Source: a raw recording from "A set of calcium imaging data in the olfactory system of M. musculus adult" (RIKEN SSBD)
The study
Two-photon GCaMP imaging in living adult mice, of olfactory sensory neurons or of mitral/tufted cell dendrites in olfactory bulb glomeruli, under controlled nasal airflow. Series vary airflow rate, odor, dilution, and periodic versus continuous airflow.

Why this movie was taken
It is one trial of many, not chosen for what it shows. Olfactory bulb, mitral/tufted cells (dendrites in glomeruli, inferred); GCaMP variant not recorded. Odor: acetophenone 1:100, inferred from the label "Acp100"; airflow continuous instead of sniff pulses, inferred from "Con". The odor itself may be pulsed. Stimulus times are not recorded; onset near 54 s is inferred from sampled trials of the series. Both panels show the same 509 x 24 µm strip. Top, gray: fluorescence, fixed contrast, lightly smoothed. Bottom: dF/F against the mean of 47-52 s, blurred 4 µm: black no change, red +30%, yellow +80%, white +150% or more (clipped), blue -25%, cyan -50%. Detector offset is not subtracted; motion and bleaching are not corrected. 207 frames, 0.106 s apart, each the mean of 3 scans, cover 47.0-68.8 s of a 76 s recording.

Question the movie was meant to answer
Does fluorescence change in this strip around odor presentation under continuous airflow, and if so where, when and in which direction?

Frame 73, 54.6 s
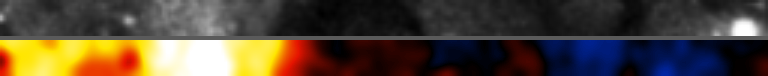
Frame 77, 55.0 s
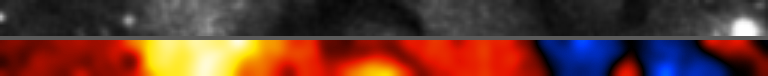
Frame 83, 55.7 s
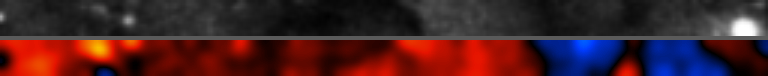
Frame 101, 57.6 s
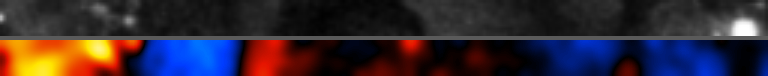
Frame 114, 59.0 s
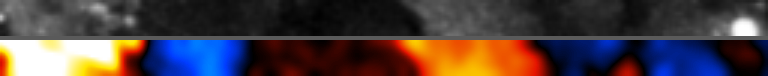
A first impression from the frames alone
The tufts driven hardest at onset go silent within two cycles and stay about 27-33% below rest for over 8 s after the bursts end. Frames show this stretch reaching about +140% at 54.6 s, barely pausing for the second burst, crossing below rest at about 56.2 s and flattening near -30%. It is still about -27% at 68.8 s, when its neighbours are near rest. The flat plateau looks like a floor, as if tonic calcium were nearly abolished. It is inference that sensory axons enter depolarisation block or desensitise, or that GABAergic inhibition persists. A high-affinity acetophenone receptor would suit the first idea, but the glomerulus is unidentified. The strongest responder being the one lost suggests that strong odor could invert the glomerular map.

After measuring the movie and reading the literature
One glomerulus stops following odor, stays dim
In one recording, one of four odor-excited patches of the mouse smell-processing region answered strongly, stopped following the odor after three pulses and stayed dimmer than its resting level for at least eight seconds after the odor response ended elsewhere, which resembles a published effect in which overdriven nose cells stop firing, though the cause was not tested here.

The tests that would establish a cause could not be run: this is one trial at one dilution, with no blank, no axonal imaging and no drug. Two measurements also went against the first reading. The region is not the sole earliest responder, because three regions cross threshold in the same frame. And its fluctuation, scaled to the remaining signal, is unchanged (0.073 before, 0.066 after), so it gives no independent evidence that firing stopped.

What is seen is firm. Of four odor-excited regions in the strip, one, about 62 um wide and the size of a glomerulus, leaves the common pattern. It makes the largest first step, about +150% with the display clipped. Its neighbours follow ten bursts 0.60 s apart; it follows about three, its rise per burst shrinking from 0.40 to 0.26 to 0.08, then staying near the level of a dark gap. It passes below rest at 56.2 s while the left and middle regions are still driven, reaches -35% at 62.7 s and remains at -28% at 68.8 s. The first reader's observation stands, except that three bursts are visible and the floor is not flat: there is partial recovery that levels off from 66 s. With background removed the deepest fall is 63-92% depending on which dark area is used, so near-silence is possible but not shown. Averaging, blur and the undeducted offset change sizes, not sign, and the fall is present in the gray panel. A spot beside the region moves less than 0.1 px between rest and the late period, and the other glomerulus-like regions end within -1% to +9% of rest, apart from a slightly raised strip. Axial focus was not measured.

The cause is inferred. The closest published result is PMC11633753, where the most sensitive glomerulus, given strong odor, responds briefly, drops below baseline during the odor and rebounds late. This also occurs in nerve terminals and its adaptation survives block of presynaptic inhibition. The adjacent strip here resembles a milder form, with a -19% dip and a rebound to +37%. But that paper's glomerulus lags and peaks lower at strong concentration, and our region shows no rebound by 8.3 s. I put depolarisation block at about 50%. Inhibition or an afterhyperpolarisation within the same glomerulus is the main rival, at about a third; PMC13066794 reports long post-odor suppression of glomeruli that had responded.

The 'inverted map' idea is not supported: the left neighbour later has the larger fractional response, and no concentration was varied. What remains is one example, with another odor and delivery, of a published kind of response. The source paper was not readable, so it may already plot this trial.

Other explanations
(1) Persistent bulbar inhibition or intrinsic afterhyperpolarisation of mitral/tufted cells, about 33%. For: two other regions are suppressed 9-17% during odor; PMC13066794 (opened) reports long post-odor suppression of ON responders in mouse glomeruli. Against: those two regions are near rest by 61-63 s and the left region, with similar fractional drive for longer, dips only about 10% and is back by about 67 s; neither excludes inhibition confined to the ROI's own glomerulus. (2) Receptor-current adaptation or desensitisation without block, about 10%. For: burst decrement in ROI and strip. Against: hard to reconcile with a fall below rest (argument of PMC11633753). (3) Loss of high pre-odor drive from airflow or ambient odor, about 5%. For: the fall requires a high resting signal. Untested. (4) Artefact (focus shift, bleaching, haemodynamic shadow, display processing), about 2%. Against: checks. Axial focus was not measured directly.

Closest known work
Nearest: PMC11633753 (opened). Same: two-photon GCaMP in mitral/tufted glomeruli, urethane-anesthetised mice in that paper (state unrecorded here), brief onset then below baseline during strong odor, delayed rebound, explained by depolarisation block of receptor neurons. Differs: ethyl tiglate and hexyl acetate rather than acetophenone; 3 or 60 s stimuli rather than about 5.5 s of bursts at 0.6 s; concentration series and nerve-terminal imaging done there only; here no ROI rebound by 8.3 s. LEFT AS NEW: another odor and delivery, one example; possibly the length of the dim phase. Others opened: PMC7198493: receptor neurons lacking OMP fall below basal firing during 2 Hz odor pulses; heterozygous cells keep firing, so it supports the mechanism, not this case. PMC13066794: post-odor suppression of ON responders, acetophenone among the odors. PMC11908152: more sensitive glomeruli are more non-monotonic with concentration, acetophenone included; attributed to inhibition, not rapid adaptation. PMC13116878: basal glomerular calcium is uneven and falls with TTX. PMC5890244: M72 receptor neurons respond to ethyl tiglate and acetophenone, a lead for identity only. PMC4585128 (abstract only): habituation after 30 s odor reflects reduced peripheral input.

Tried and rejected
Lateral drift, duplicate frames, bleaching, clipping as causes: rejected. Could the display processing have produced it? The mean of 3 scans, the 4 um blur, the colour clip and the undeducted offset alter size (they lower peaks and shrink the fall) but cannot create a sign reversal in a 62 um region whose neighbours, processed identically, stay or return near rest; the fall is also present in the gray panel, which is not baseline-divided. Earlier claim that reduced fluctuation (SD 0.034 to 0.012) supports loss of spontaneous activity: withdrawn, since relative fluctuation is 0.073 to 0.066. Earlier claim that the ROI responds first: narrowed to a three-way tie in onset frame with the largest first step. Burst-frequency amplitude in the ROI after 57 s is 0.027, like the gap (0.022) and its own pre-odor value (0.026), so no surviving bursts are claimed, though its left third keeps 0.08-0.10. ROI-strip correlation changes from +0.25 to -0.63: opposing slow trends, not evidence of inhibition. A check failed and was rerun as a check.

